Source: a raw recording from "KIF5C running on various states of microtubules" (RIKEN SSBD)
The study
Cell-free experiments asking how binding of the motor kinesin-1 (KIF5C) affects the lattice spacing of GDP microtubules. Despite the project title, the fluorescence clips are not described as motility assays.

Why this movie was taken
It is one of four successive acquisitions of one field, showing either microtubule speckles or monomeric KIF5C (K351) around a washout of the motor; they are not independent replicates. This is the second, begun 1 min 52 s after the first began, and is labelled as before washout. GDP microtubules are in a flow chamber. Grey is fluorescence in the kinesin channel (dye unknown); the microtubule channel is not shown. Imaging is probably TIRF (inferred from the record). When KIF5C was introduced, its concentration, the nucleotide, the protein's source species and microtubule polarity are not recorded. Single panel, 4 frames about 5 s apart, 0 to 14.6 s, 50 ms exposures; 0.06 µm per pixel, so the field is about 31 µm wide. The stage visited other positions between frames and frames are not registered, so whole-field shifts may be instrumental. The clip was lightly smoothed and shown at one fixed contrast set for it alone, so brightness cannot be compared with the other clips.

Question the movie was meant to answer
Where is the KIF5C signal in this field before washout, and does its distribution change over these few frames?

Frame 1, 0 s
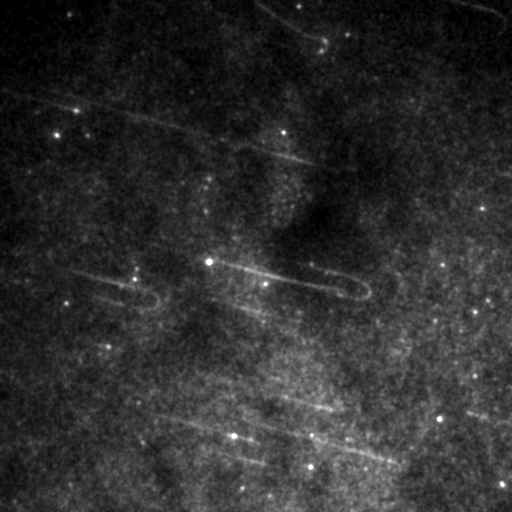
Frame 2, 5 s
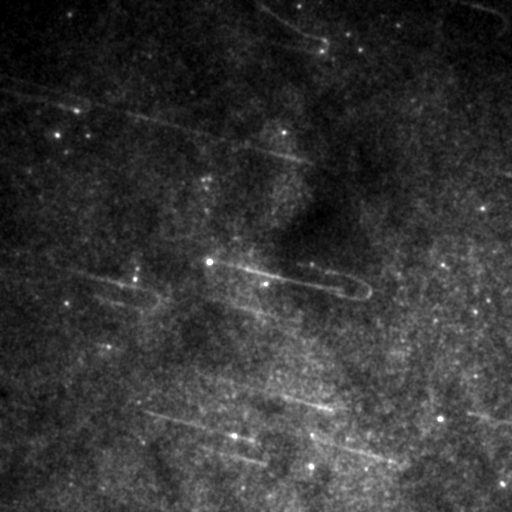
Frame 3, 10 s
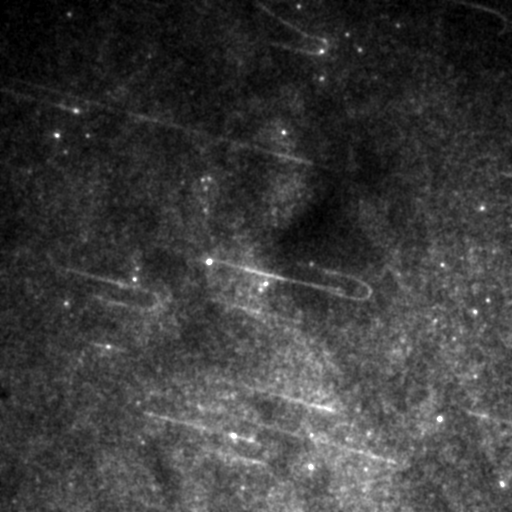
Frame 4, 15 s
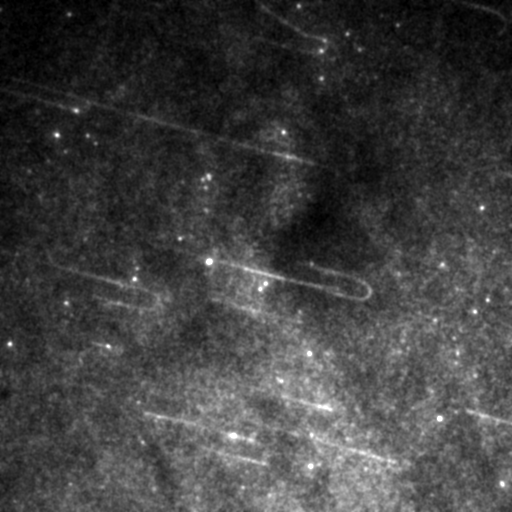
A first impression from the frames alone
Hairpin bends imply a wall strain close to the lattice stretch KIF5C can cause. Frames show KIF5C following three tight turns; the central one persists throughout with a radius of about 0.5 µm, and its bend is no dimmer than the return arm. Geometry: a tube about 12.5 nm in outer radius bent to 0.5 µm has roughly 2.5% stretch on its outer wall. The cited expansion of about 0.16 nm per dimer of about 8.2 nm is roughly 2%. Inference: a bend could be held if motor-bound, expanded protofilaments occupy the outside while the inside stays compact, so KIF5C would stabilise curvature rather than only mark it. Surface pinning remains the simpler alternative.

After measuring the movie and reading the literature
Hairpin microtubules are probably flow-bent and pinned
In one field, three of three hairpin-shaped microtubules carry kinesin, but on a simple calculation they are bent too tightly for the motor's known lattice stretch to hold alone; what holds them was not tested, and the idea that kinesin can lock a bend is already in print.

What holds these bends was not tested: there is no motor-free control, no tubulin channel, and no view of the bends after motor loss. What follows concerns three hairpins in one field.

Seen: kinesin signal follows 3 of 3 tight turns in 4 of 4 frames, and the turns stay put for 15 s. Two methods, checked on synthetic turns, put their radii near 0.5 µm: 0.39-0.52 by circle fit and 0.42-0.53 by turning angle, both reading 6-10% low. The first reader's geometry is right. The hairpins are present in single frames, so averaging did not create them; smoothing and projection can bias a radius only modestly.

Brightness goes partly against my reading. By medians, bends are mostly brighter than their arms in all three hairpins: central 1.6-2.0, left 1.0-1.6, top 1.2-2.7 times. By means the top hook is 0.85. Puncta, uneven illumination, a possible overlapping filament and an equally bright straight stretch prevent reading this as motor preference for curvature, but do not exclude it.

Calculated: a 2.5% outer-wall stretch resembles a 2% lattice expansion, but the wall-to-wall difference is 5%. If the convex half expands by 2% and the rest stays compact, the natural radius is about 0.9 µm. For 3 of 3 hairpins that supplies roughly half to two thirds of the curvature. Assuming linear elasticity and the cited expansion, something outside must supply the rest. A 3% expansion would nearly remove this conclusion, but the cited kinesin value is lower.

Inferred: the outside load is attachment to the glass after bending by flow. All three hairpins and a partial fourth open left, and the well-traced straight stretches lie at 12-16°; weaker traces scatter more. Motor-free GDP microtubules loaded in alternating flow do become fixed while bent (PMC13159159).

The washout clip cannot decide: filament signal is gone from straight and bent sites alike, leaving only puncta and patches.

The idea is in print. The nearest paper opened, a 2025 review (PMC12186500), describes kinesin locking a flow-bent GDP microtubule and its recoil on release, with convex-side binding still undemonstrated. It credits Peet et al. 2018, which was closed to me, as was the probable source, Shima et al. 2018.

Verdict: real observation, sound radius, unsupported inference, known mechanism. What remains new is a bound from calculation: expansion of the cited size could account for about half to two thirds of the curvature in these three hairpins.

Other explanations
1. KIF5C expansion alone holds the bend: about 5%. Against: at 2% it supplies about half to two thirds of the curvature. For: bends mostly brighter; a 3% expansion would nearly suffice, but the cited kinesin value is about 0.16 nm per dimer, 2%.
2. KIF5C shares in holding flow- or pinning-imposed bends (bend-locking): about 22%, not excluded. For: median bend/arm ratios above 1 in 3 of 3 hairpins in nearly all settings; mechanism described in print. Against: top mean-based ratio 0.85 and left only 1.22; central straight stretch equally bright; no tubulin normalisation.
3. Sub-feature, why bends look brighter: local illumination, height above glass, dye orientation on the only steep segments, bound puncta or an overlapping filament, about 65%; true curvature preference about 35%. These cannot be separated here.
4. Tracing, projection or processing artefact: under 3%. The hairpins are seen in single frames, so averaging did not make them. The 1-pixel smoothing and blur bias radii by 6-10%, measured on synthetic turns. The image is a 2D projection: a tilted loop would look tighter, but signal around the whole loop limits tilt if imaging is TIRF (inferred).

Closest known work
Nearest opened: PMC12186500 (Biochem Soc Trans 2025 review). Its Fig. 4g caption and text say flow bending expands one side and compacts the other, effectors can bind the expanded side and lock the bend, and microtubules recoil straight when kinesin is released; preferential convex-side binding 'remains to be directly demonstrated'. Same: the whole proposed mechanism. Differs: controlled flow experiments there, a static snapshot here. Left as new: only the radii of three hairpins and a calculated bound on the lattice contribution.
PMC5937683 (Peet et al. 2018; not openable): primary source for bend-locking, known only through that review.
PMC10022682 (opened): cites ~1.64 Å per tubulin expansion (Peet) and KIF5C lattice switching (Shima); no hairpins in passages read.
PMC13159159 (opened): GDP microtubules bent by alternating flow and fixed at both ends without motor. Same: likely origin. Differs: studies repair.
PMC4379470 (opened): motor-free bundles bent by flow, critical radius about 1 µm where some break. Differs: bundles; our single lines are tighter.
PMC9998277 (abstract only): CAMSAP3 D2 expands the lattice by about 3%; not kinesin.
PMC6279379 (not openable).

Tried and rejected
Automatic ridge tracing failed (radii near zero); replaced by hand-seeded refinement with synthetic controls. The 1.0 µm circle window was rejected for bias, and the 2.0 µm window because the arc departs from a circle (a check rms up to 37 nm). Results against my reading: peak signal correlates with curvature at 0.66, 0.40 and 0.54, and median bend/arm ratios exceed 1 in 3 of 3 hairpins. My earlier statement that there was no consistent relation rested on mean-based ratios and is withdrawn; the relation is confounded, not absent. My earlier 'about twice as curved' is softened to a 0.48-0.68 share after the second radius method. Whole-clip registration to the wash clip was unreliable. Literature searches: checks.

